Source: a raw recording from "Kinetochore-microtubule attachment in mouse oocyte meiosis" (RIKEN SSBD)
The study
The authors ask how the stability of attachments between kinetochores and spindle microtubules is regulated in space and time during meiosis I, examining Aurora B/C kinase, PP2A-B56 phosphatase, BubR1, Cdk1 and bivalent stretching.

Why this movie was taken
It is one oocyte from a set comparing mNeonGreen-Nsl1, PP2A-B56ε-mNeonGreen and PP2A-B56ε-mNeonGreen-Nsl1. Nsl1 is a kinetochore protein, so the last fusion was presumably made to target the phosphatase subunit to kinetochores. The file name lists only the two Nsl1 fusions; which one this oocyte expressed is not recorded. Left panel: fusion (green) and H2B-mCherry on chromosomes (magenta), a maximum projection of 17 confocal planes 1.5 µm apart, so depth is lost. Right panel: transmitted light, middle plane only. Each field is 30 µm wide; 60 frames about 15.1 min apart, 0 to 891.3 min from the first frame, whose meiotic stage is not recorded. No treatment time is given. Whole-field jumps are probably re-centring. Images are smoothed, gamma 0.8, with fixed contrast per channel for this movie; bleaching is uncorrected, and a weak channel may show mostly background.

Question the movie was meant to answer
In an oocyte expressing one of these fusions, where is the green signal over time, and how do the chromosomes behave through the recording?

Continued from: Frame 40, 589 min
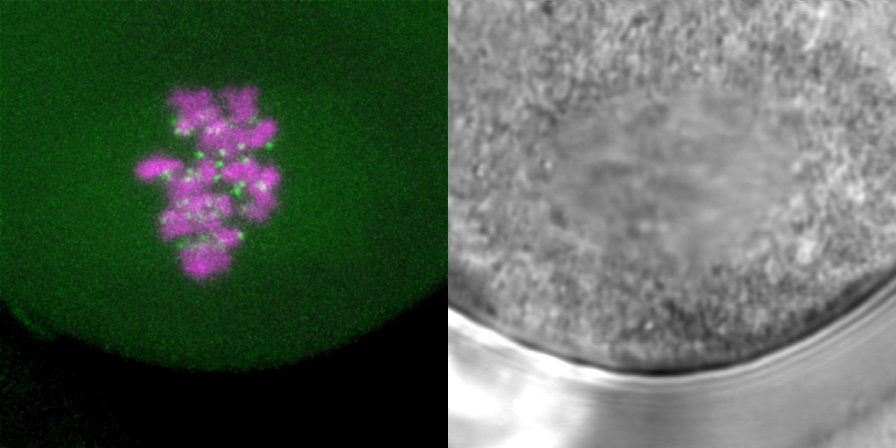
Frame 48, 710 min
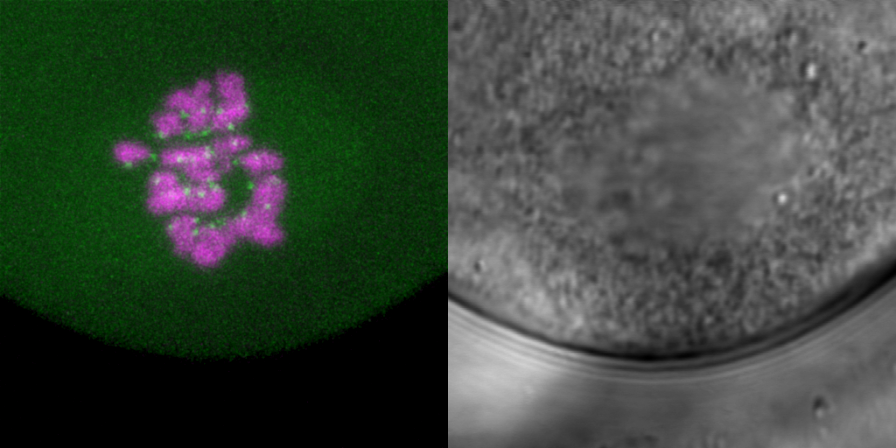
The oocyte stays in meiosis II but does not tighten its chromosomes into a plate, about 4.5 hours after anaphase I. The band at 589 min was not the start of steady congression: it opens by 604 min, several chromosomes stand apart by 695 min, and at 710 min some form an arc around a gap. The group spans about 13 by 11.5 µm, slightly deeper along the spindle axis than before. One side of the group has a protruding chromosome throughout, touching its neighbours at 604 min and standing clear by 695-710 min, when its nearest fusion punctum lies on the inward side; whether it is always the same chromosome is uncertain.

Nsl1-fusion puncta still favour the interior and inward chromosome ends, with arms outward. A beltlike prometaphase arrangement, or a plate seen obliquely, could produce this. Close pairs of puncta fit sister kinetochores, but overlap is possible, so bi-orientation stays unproven. No chromatid sets separate; in other work, cytostatic factor holds unfertilised oocytes in metaphase II.

Diffuse fusion signal falls by about 40% from 589 to 634 min, then recovers almost fully by 695-710 min, and chromosomal H2B dips and recovers with it. Changing imaging depth therefore explains much of the swing, while the puncta vary little. The faint haze fills the spindle zone.

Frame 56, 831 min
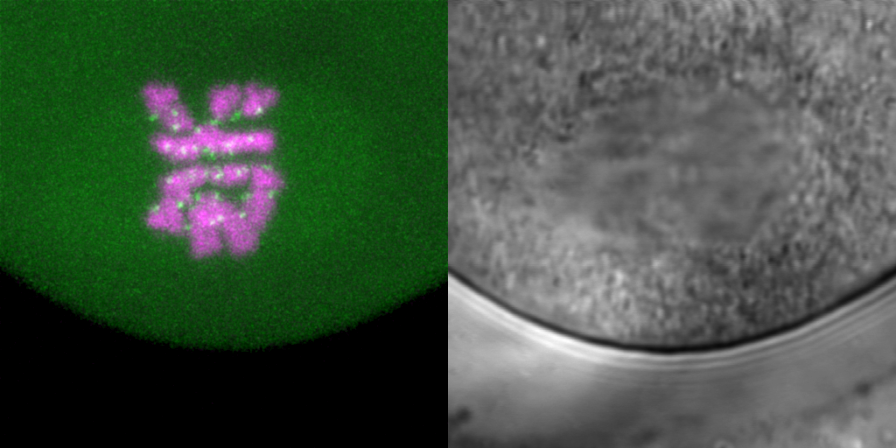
The oocyte holds in meiosis II, about 6.5 hours after anaphase I, with its chromosomes drawn closer to the spindle equator but still not in a thin plate. The outlying chromosome has joined the group by 725 min, and the group narrows along the spindle axis from about 11.5 to 9 µm, mostly by 786 min. It still loosens at times, as at 816 min when two bodies stand apart on one side, so kinetochore pulling probably remains active and imperfectly balanced.

Outer chromosomes have forked ends pointing away from the group, with Nsl1-fusion puncta at their inner ends. Forking fits sister arms that lost cohesion at anaphase I while remaining joined at centromeres. Central bars run along the spindle axis with several puncta, probably chromosomes overlapping end to end in a belt seen side-on.

No chromatid sets separate, consistent with cytostatic-factor arrest. Diffuse fusion signal rises again, with no clear gain at kinetochores, so imaging depth may contribute; fusion identity remains open.

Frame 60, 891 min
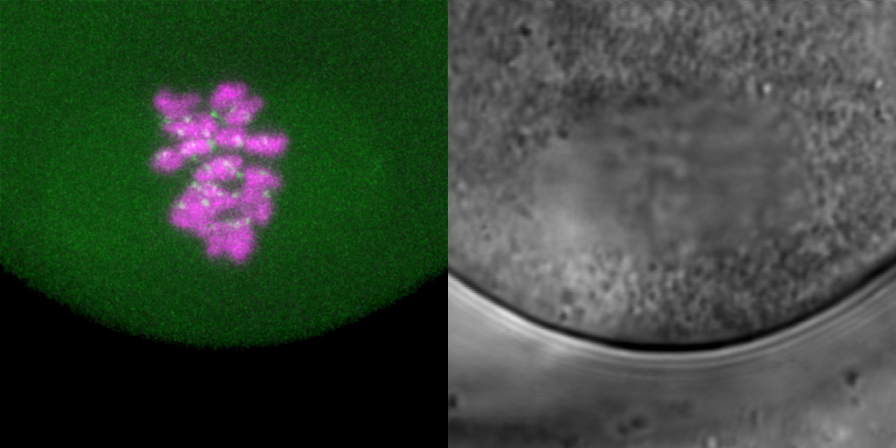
The oocyte holds its meiosis II arrest to the end of the recording, about 7.5 hours after anaphase I, while its chromosomes keep shifting about the spindle equator without forming a thin plate. The group fluctuates between about 8.5 and 10.5 µm deep along the spindle axis. It tilts by 861-876 min, and its long central bars break up into shorter, offset rods by 891 min. This supports the view that the bars were several chromosomes overlapping end to end. Uneven kinetochore pulling and spindle tilt could both contribute.

Nsl1-fusion puncta stay mostly inside the group, with arms splaying outward, but paired sister kinetochores cannot be traced reliably. The organelle-poor spindle zone lies roughly parallel to the nearby cortex, as actin-anchored meiosis II spindles do in other work. No chromatids separate, consistent with cytostatic-factor arrest.

Diffuse fusion signal dips by about a sixth, and the puncta weaken by a similar or slightly larger fraction while H2B holds steady, so both pools may be fading together through bleaching or turnover. Overall, the fusion remained kinetochore-associated through both meiotic stages; this oocyte alone cannot show whether it carried PP2A-B56ε.

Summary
A mouse oocyte halves its genome by capturing kinetochores on spindle microtubules, pulling homologues toward opposite poles and then cleaving arm cohesin. This oocyte began in prophase I, with fusion foci on chromatin around an intact nucleolus. The nuclear envelope broke down between 30 and 45 min, presumably through rising Cdk1 activity. Bivalents condensed, then spread with many kinetochores facing inward (76-211 min), as on a growing microtubule ball. From 227-242 min most separable bivalents shared an axis with puncta at opposite ends, so the unlabelled spindle had probably become bipolar. Kinetochore fusion signal about doubled from 76 to 332 min. Stretching was unequal, and the band narrowed and reopened rather than forming a thin plate. Homologues separated between 423 and 438 min, about 6.5 hours after envelope breakdown; the puncta dimmed, and a polar body formed from about 453 min. The retained chromosomes entered meiosis II without rebuilding a nucleus, gathered loosely near the equator by 589 min, and stayed unseparated to 891 min, consistent with cytostatic-factor arrest.

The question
The movie answers this partly. Location and behaviour are fairly clear: the fusion marks probable centromere clusters at 0 min, inward-facing puncta on many bivalents at 106 min, opposite bivalent ends at 242 min, mostly the outward edge of the visible anaphase set at 438 min, and puncta mainly inside the meiosis II group at 529-891 min. A diffuse pool falls to near the display floor by about 347 min, lingers faintly in the spindle zone, and returns from 483 min, peaking near 786 min. Bivalents scatter, bi-orient, align raggedly and separate at 423-438 min. The movie does not show which fusion is present, whether PP2A-B56ε alters attachment stability, or whether segregation was equal, because the other set was cut off and microtubules are unlabelled. Other oocytes of the set give a hint. One (L5) behaves like this one: clear prophase foci, puncta that brighten before anaphase, no midzone band. Two (L13, L17) show a dimmer fusion with no visible prophase foci and a bright anaphase midzone band. PP2A-B56 may be redirected to central-spindle KIF4A in anaphase [PMC12357305], so this oocyte more likely carried Nsl1 alone, but expression level could also differ.

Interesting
1. Stretching differs among bivalents under apparently the same spindle (242 min: one rod near 7 µm, others plump). Crossover position, chromosome size or attachment state could set compliance. Heterogeneity is fairly certain, but the longest rod may be two overlapping bivalents. Test: track kinetochore pairs in 3D, with chromosome identity and crossover (MLH1) mapping.

2. Anaphase began from ragged tiers (423 min), and meiosis II chromosomes also stayed loose. L5 looks similarly ragged before anaphase, so this is not peculiar to one oocyte; spindle tilt still limits comparison with L13 and L17. The checkpoint may tolerate imperfect alignment, or the fusion may alter congression. The raggedness is moderately certain, since projection exaggerates depth; the cause is unknown. Test: compare identified fusions with uninjected oocytes, using labelled microtubules, Mad2 and cold-stable attachment assays.

3. Kinetochore fusion signal doubles through meiosis I while the diffuse pool shrinks, then drops by about a third at anaphase and stays low in meiosis II although the diffuse pool recovers. Kinetochores may gain binding sites as Cdk1 rises and lose them at anaphase, and resolving sister kinetochores would halve each punctum. The meiosis I rise is fairly certain, because bleaching would oppose it and H2B did not brighten; the late diffuse rise is less so, because H2B brightened too. Test: whole-oocyte calibrated imaging, with translation blocked and FRAP at kinetochores.

